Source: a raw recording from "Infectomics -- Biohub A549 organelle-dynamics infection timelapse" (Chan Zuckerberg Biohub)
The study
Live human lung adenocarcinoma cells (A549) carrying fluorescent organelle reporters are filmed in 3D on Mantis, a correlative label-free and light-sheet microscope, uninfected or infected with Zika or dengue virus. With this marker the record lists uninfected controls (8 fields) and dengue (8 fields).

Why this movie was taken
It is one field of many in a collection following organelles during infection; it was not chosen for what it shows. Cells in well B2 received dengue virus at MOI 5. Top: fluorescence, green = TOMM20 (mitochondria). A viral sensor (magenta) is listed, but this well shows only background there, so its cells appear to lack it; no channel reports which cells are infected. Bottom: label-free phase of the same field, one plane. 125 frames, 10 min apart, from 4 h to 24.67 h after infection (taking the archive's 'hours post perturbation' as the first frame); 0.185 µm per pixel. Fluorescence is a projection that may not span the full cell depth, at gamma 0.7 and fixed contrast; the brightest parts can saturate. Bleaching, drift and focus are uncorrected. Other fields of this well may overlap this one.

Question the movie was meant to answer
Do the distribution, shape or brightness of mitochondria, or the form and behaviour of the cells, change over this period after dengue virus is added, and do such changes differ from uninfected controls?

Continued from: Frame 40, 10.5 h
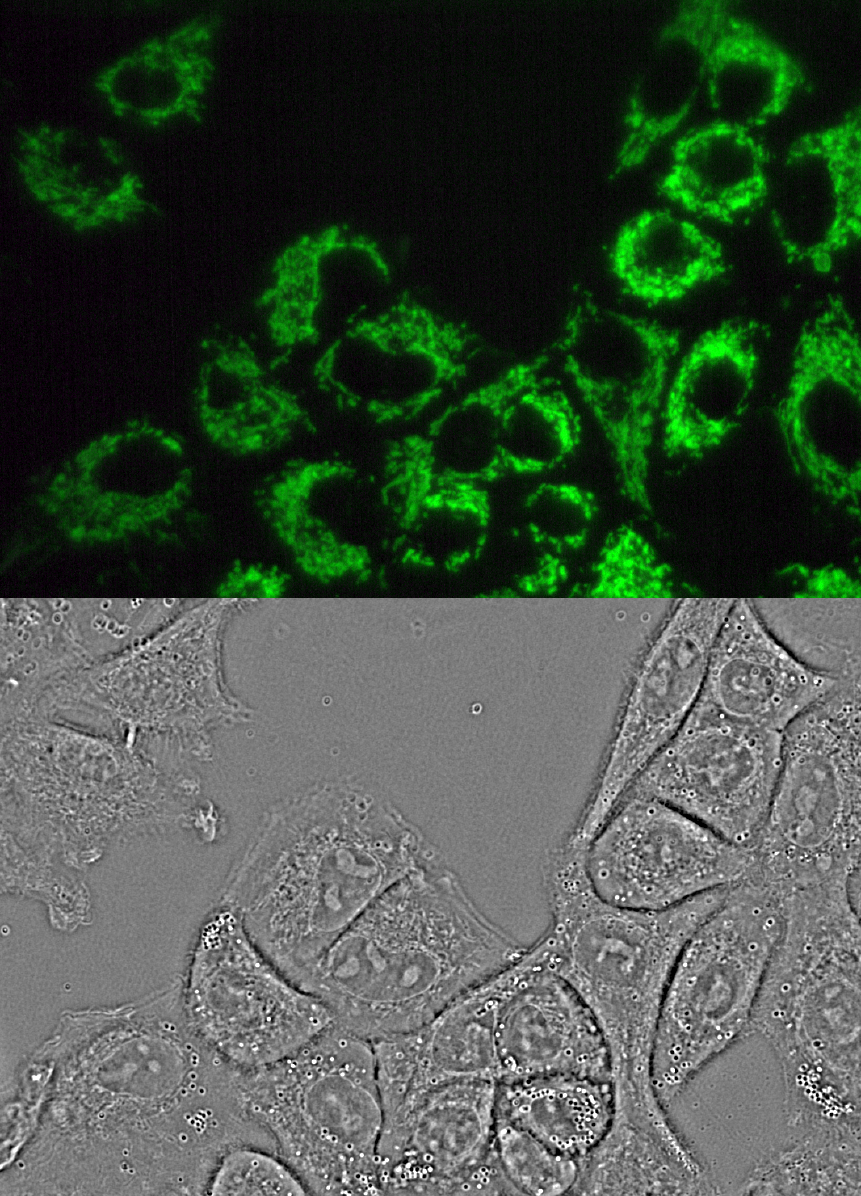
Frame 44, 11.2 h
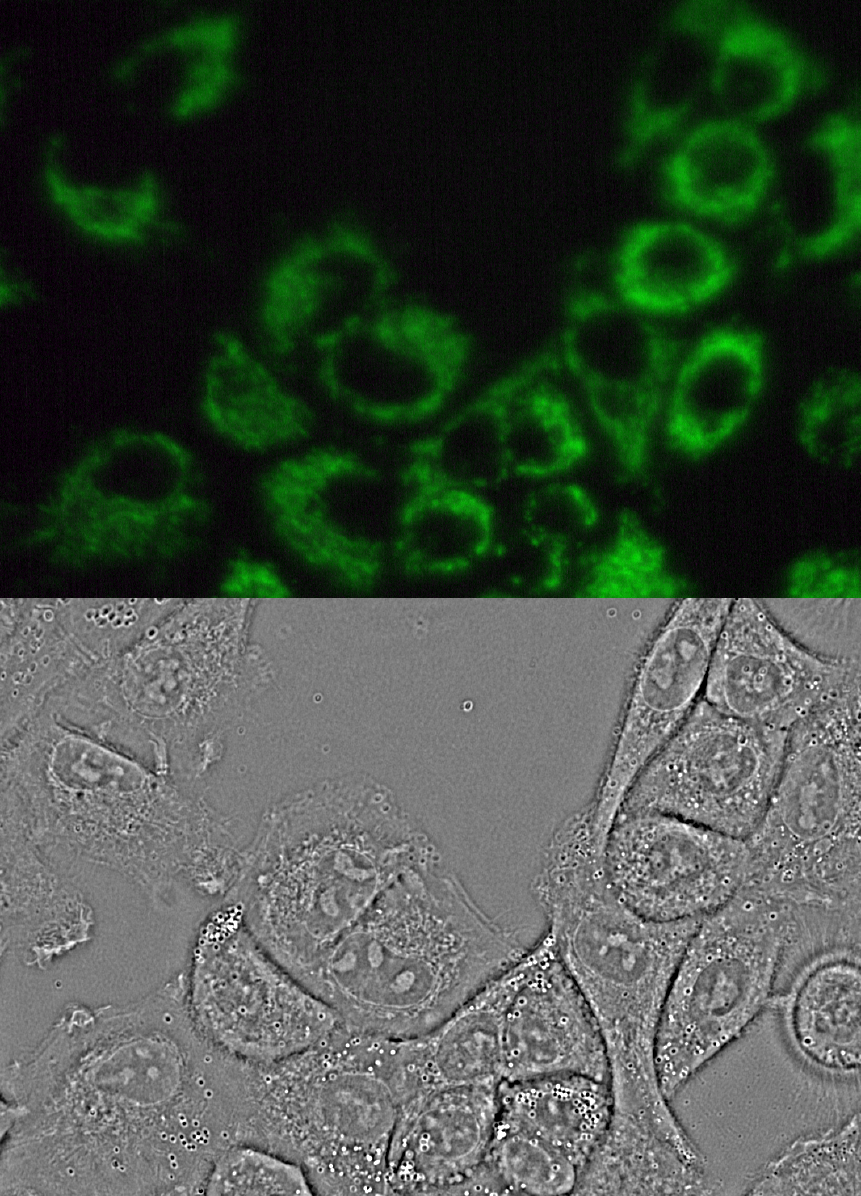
A flat cell at the right edge, below the one with the hollow ring, is probably entering mitosis, which would be the fourth such entry in this field. At 10.8 h its mitochondria still sweep broadly around the nucleus. By 11.0 h the body has drawn in behind a sharp edge, and by 11.2 h it is round, with dim, scattered TOMM20 and a thin tether to its neighbour. Chromosomes are not resolved, but the sequence matches the earlier divisions.

The upper-edge daughters keep flattening over open substrate, and their nuclei now show clear nucleoli. Their mitochondrial rings open into crescents on one side of each nucleus, probably as microtubules and nuclei reposition after division. The vesicle-rich cell's mitochondria again overlie its nucleus.

The hollow TOMM20 ring, about 2.6 µm across when round, looks elongated at 10.8 h and is small and blurred among its neighbours at 11.0 h. A pale body of similar size lay at the same place in phase at 10.5 h, so it is probably a swollen mitochondrion or an outer membrane wrapped around an inclusion, rather than a chance loop of filament. The smooth, dim networks at 11.2 h reflect lost focus, not fusion or dengue damage.

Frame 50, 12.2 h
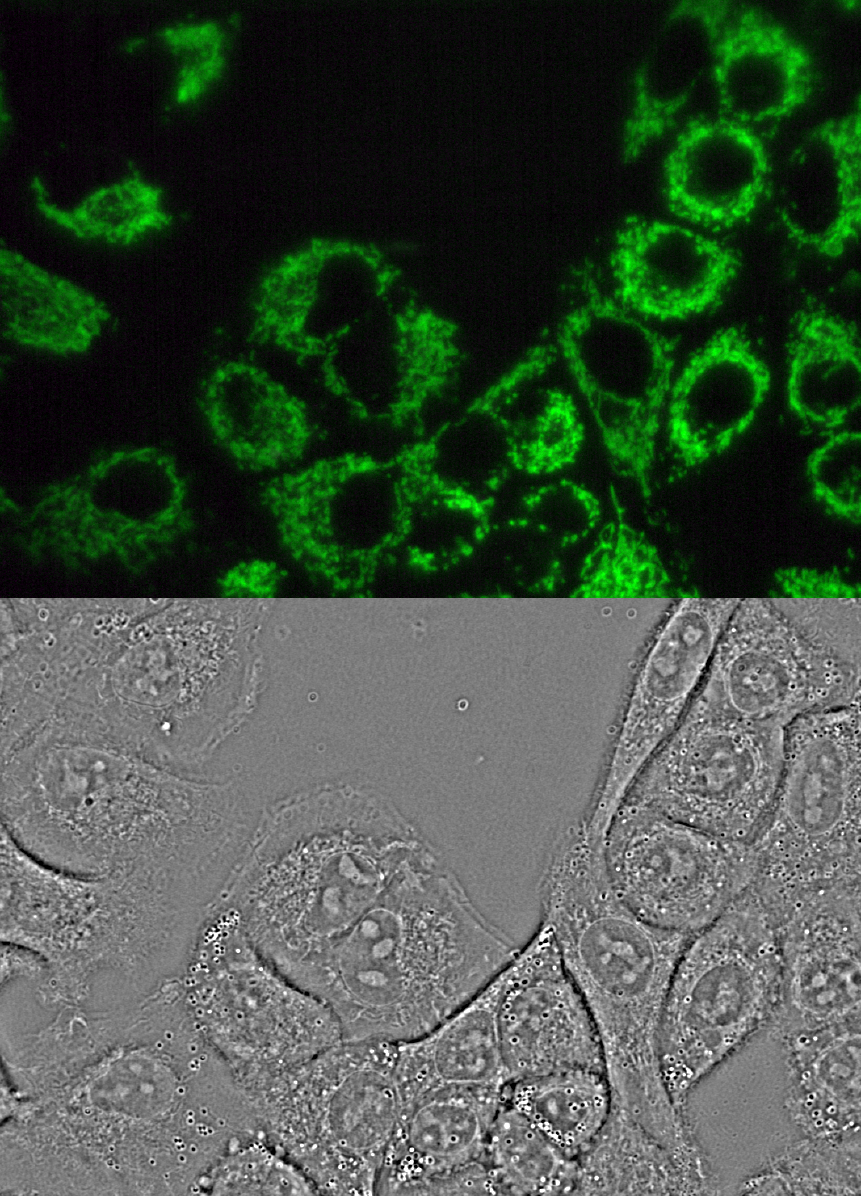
The right-edge cell has divided, confirming that its rounding was mitotic entry and making this the fourth division. Two bodies are present by 11.3 h. They flatten quickly, and by 12.2 h both show nucleoli and mitochondria wrapped around clear nuclei, so these daughters have rebuilt an interphase layout within about an hour. In the cell above them the hollow TOMM20 body is round again from 11.3 h and still there at 12.0 h, so it is a lasting structure that moves with the network.

Another cell crawls in from the left edge, bringing its mitochondria as a dense, advancing mass. In the pair bordering the gap, mitochondria shift to opposite outer sides while the nuclei lie closer to the shared junction, probably because the cells are repolarising away from each other. The vesicle-rich angular cell's mitochondria reopen around its nucleus again, which suggests recurrent reshaping.

In the small vesicle-laden cells low in the island, TOMM20 forms beads in sparse rings. One neighbour's ring looks smooth only at 11.3 h; otherwise it keeps the lopsided clump it had at 10.8 h, so no new fragmentation is shown there. Neighbours keep filaments in the same focus, so local fission in the beaded cells is possible, but division history, stress or infection cannot be separated.

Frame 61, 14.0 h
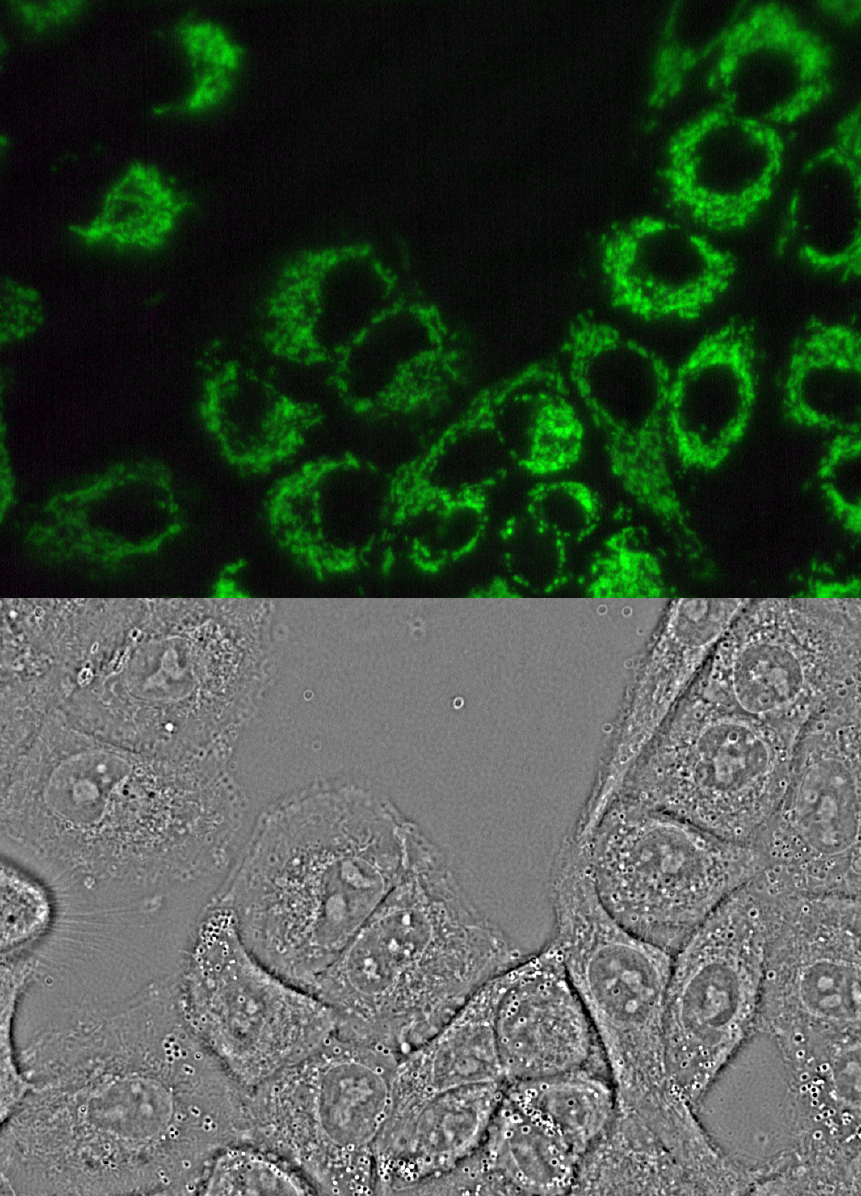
The cell that crawled in from the left edge abruptly reverses. Its body is still spread at 13.7 h, but by 14.0 h it has shrunk to a smooth, sharp-edged dome with fine retraction fibres radiating across the ground it left. Most of the cell now lies beyond the field, so only a small, dim patch of its TOMM20 can be seen. Mitotic rounding is likely, given the earlier divisions and the same fibres around the upper-edge cell when it divided, but no chromosomes are resolved and simple retraction remains possible.

In the wedge-shaped compact cell, mitochondria gather from a loose ring into a dense cluster over and beside the nucleus by 12.8 h and stay there, probably drawn along microtubules. Such clustering can accompany stress or infection, but one cell cannot show which.

A small vesicle-laden cell below rounds around 13.0 h and reflattens by 14.0 h without dividing. Its beaded mitochondria reappear around the nucleus, so the beading persists while its neighbour's ring becomes more continuous.

In the gap-bordering pair, one cell's mitochondria return around its nucleus, so the opposed polarity was temporary.

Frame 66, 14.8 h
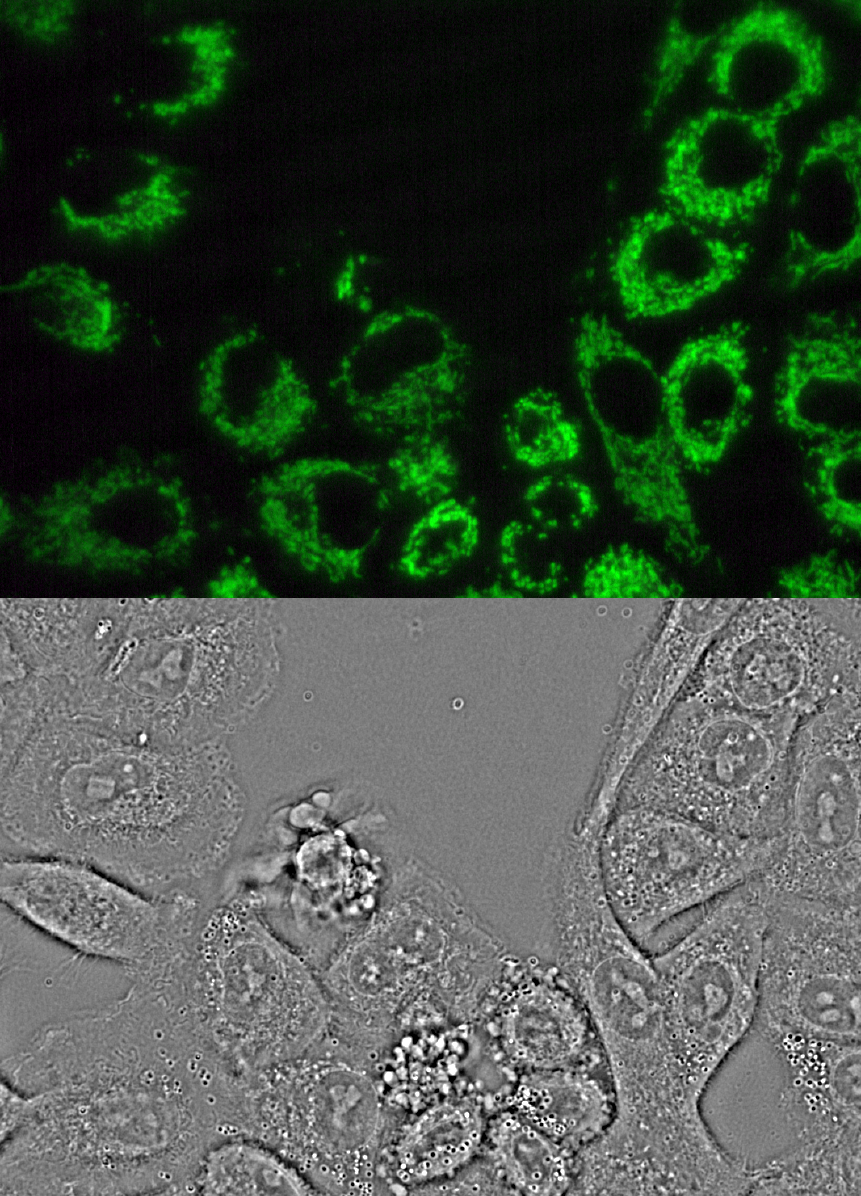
Two cells die in this interval, the first deaths seen here. In the vesicle-laden cluster, the cell beside the wedge-shaped one is still spread at 14.2 h, but by 14.3 h it collapses into blebs and its mitochondrial network shrinks to a small clump. In the gap-bordering pair, one cell remains spread at 14.5 h, balloons into large blebs by 14.7 h, and is a shrunken, granular remnant with little TOMM20 by 14.8 h. Apoptosis is probable: caspase-activated actomyosin would drive such blebbing. Lytic death is not excluded. Dengue infection could be the trigger, but so could stress or background death.

The first cell's neighbours contract behind ragged edges, their mitochondria in tighter, beaded rings. They keep their nuclei, so they may be stressed or recoiling from lost contacts. The second cell's partner retains filaments.

The left-edge cell is a smooth dome until 14.3 h and returns as a spindle at 14.5 h. Half an hour of rounding followed by quick re-spreading along retraction fibres would suit mitosis, and because most of the cell was outside the field, a division there could have gone unseen; transient retraction is the alternative.

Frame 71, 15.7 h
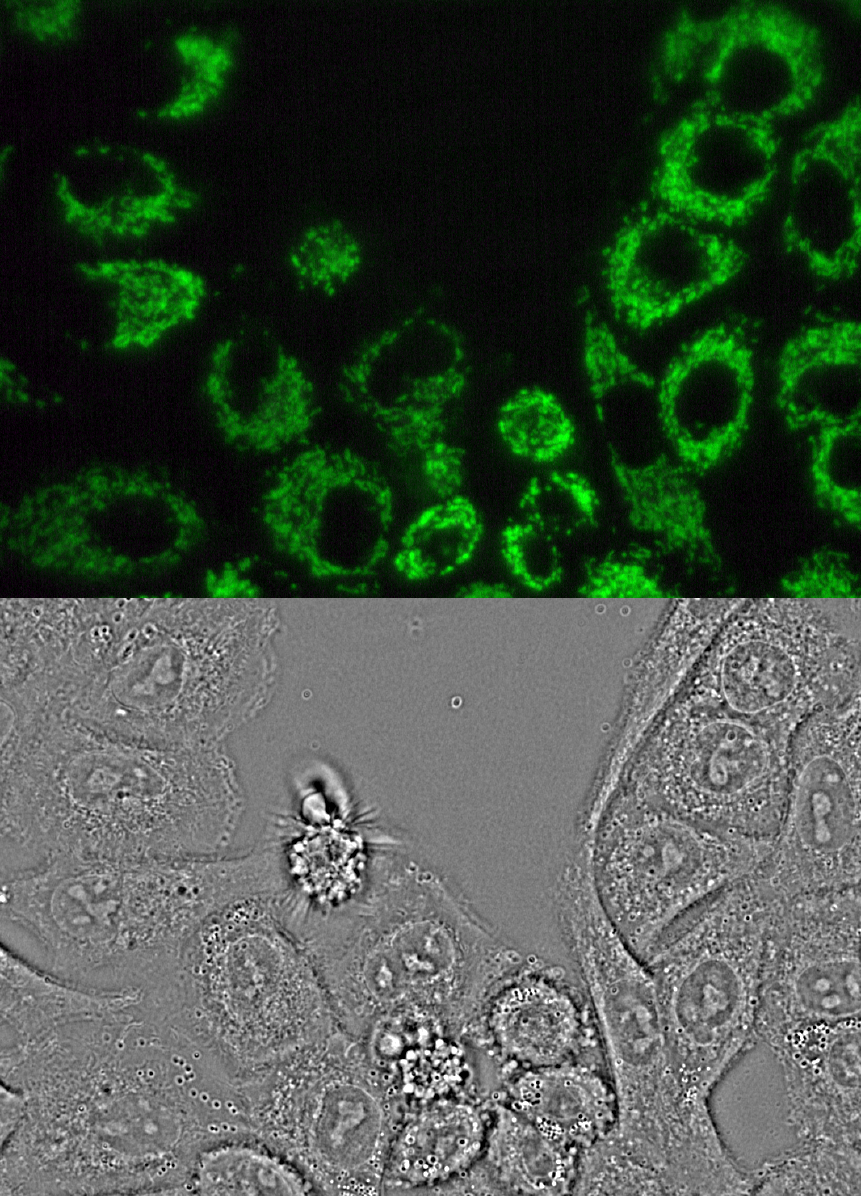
Both dying cells keep blebbing but have not disintegrated. The gap-bordering cell stays a small, bleb-covered sphere held by retraction fibres. Its TOMM20 reappears at 15.0 h and by 15.5 h forms a round cluster of separate dots, so the scarce signal at 14.8 h probably reflected mitochondria outside the projected depth, not their loss. This compact, retained cluster favours apoptosis over early lysis, and the dots suggest fragmented mitochondria. TOMM20 can remain even after the outer membrane is permeabilised, so it does not show that they still function. The other dying cell shrinks further beside a smooth bubble, and its clump becomes smaller and dimmer.

The wedge-shaped neighbour, a daughter of the 6.8 h division and now vesicle-rich, rounds up, and its mitochondrial ring closes into a beaded disc over the nucleus, perhaps through stress or contraction. Small vesicles or blebs fringe its margin, but it has not ballooned like the dying cells.

The left-edge cell flattens by 15.0 h and then extends toward the dying cell, fanning its mitochondria ahead of its nucleus, probably as it repolarises into freed space. Whether dengue drives any of this remains unknown.

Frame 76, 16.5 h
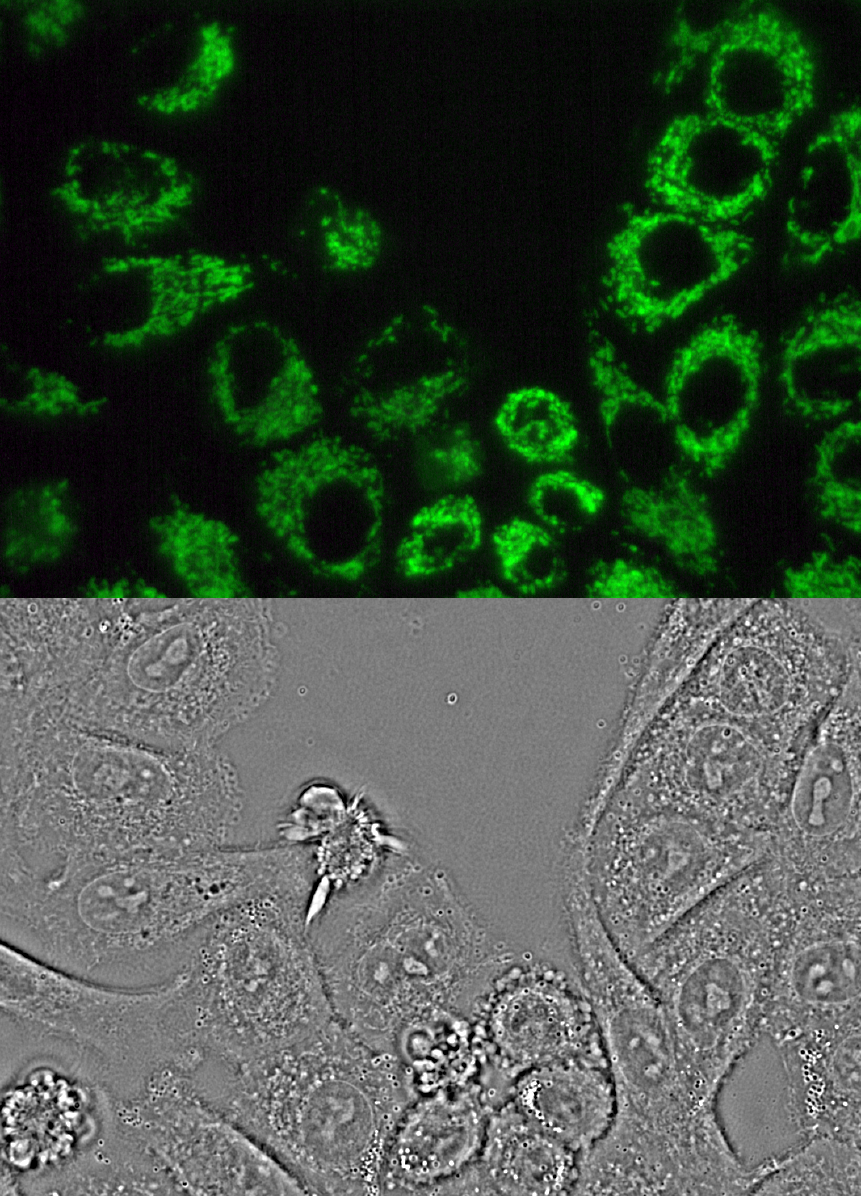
A third cell dies, the flat one at the lower left. At 15.7 h it is still broadly spread, with a nucleus and an open mitochondrial network, but by 15.8 h it has contracted into large blebs. By 16.0 h it is a compact, bleb-covered body with TOMM20 in a dim patch, part of which may lie outside the projected depth. Apoptosis is again probable. Its network showed no obvious collapse beforehand, so mitochondrial change gave little warning. Three deaths within about 1.5 h suggest a common stress, possibly dengue, though light exposure or background death could also contribute.

Living neighbours exploit the vacated ground: the lower-edge cell advances with a dense mitochondrial mass, and a cell at the left edge extends a pointed process. The former left-edge migrant elongates further, its filaments aligning with its axis as expected for transport along polarised microtubules.

The rounded vesicle-rich cell's mitochondria reopen towards a ring, but its ragged edge persists, so it remains stressed without having collapsed.

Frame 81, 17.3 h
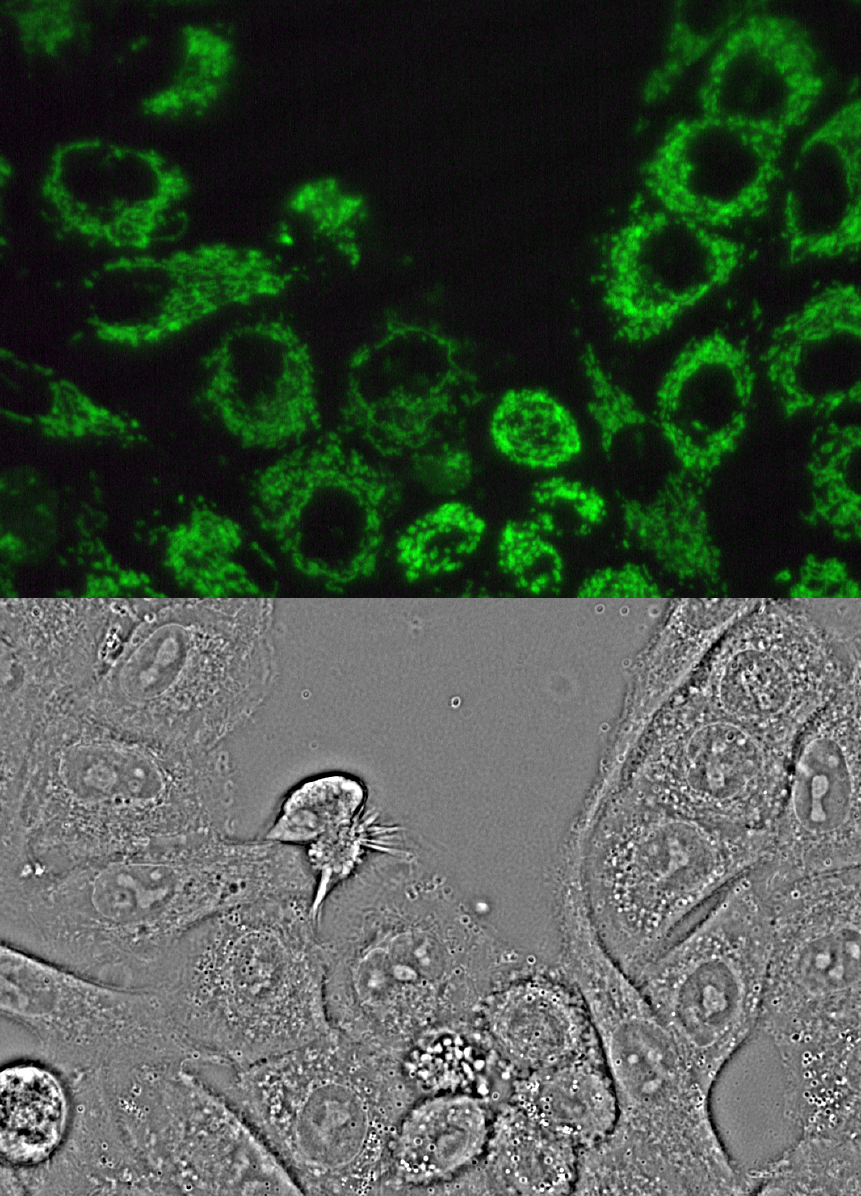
The three dying cells now follow different courses. The flat lower-left cell stops blebbing: its blebs give way to a swollen lobe at 16.8 h, and from 17.0 h it is a smooth, round body with dark granular contents, while TOMM20 fades to a faint haze. This suggests that cortical contraction has ended and the cell is swelling, perhaps as secondary necrosis after apoptosis, although mitochondria may also lie outside the projected depth. The cell in the vesicle-laden cluster shrinks to dense granules with dim TOMM20.

The gap-bordering cell instead broadens one bleb into a smooth, fan-like lobe, and its mitochondria spread into it by 17.3 h. This could be a large bleb or an attempt to respread, so its death, which I reported earlier, is less certain.

The rounded vesicle-rich cell's mitochondria close again into a beaded disc over its nucleus, so the reopening was temporary. The gap-bordering cell's partner keeps thin filaments around its nucleus, without fragmenting. Infection cannot be assigned to either pattern.

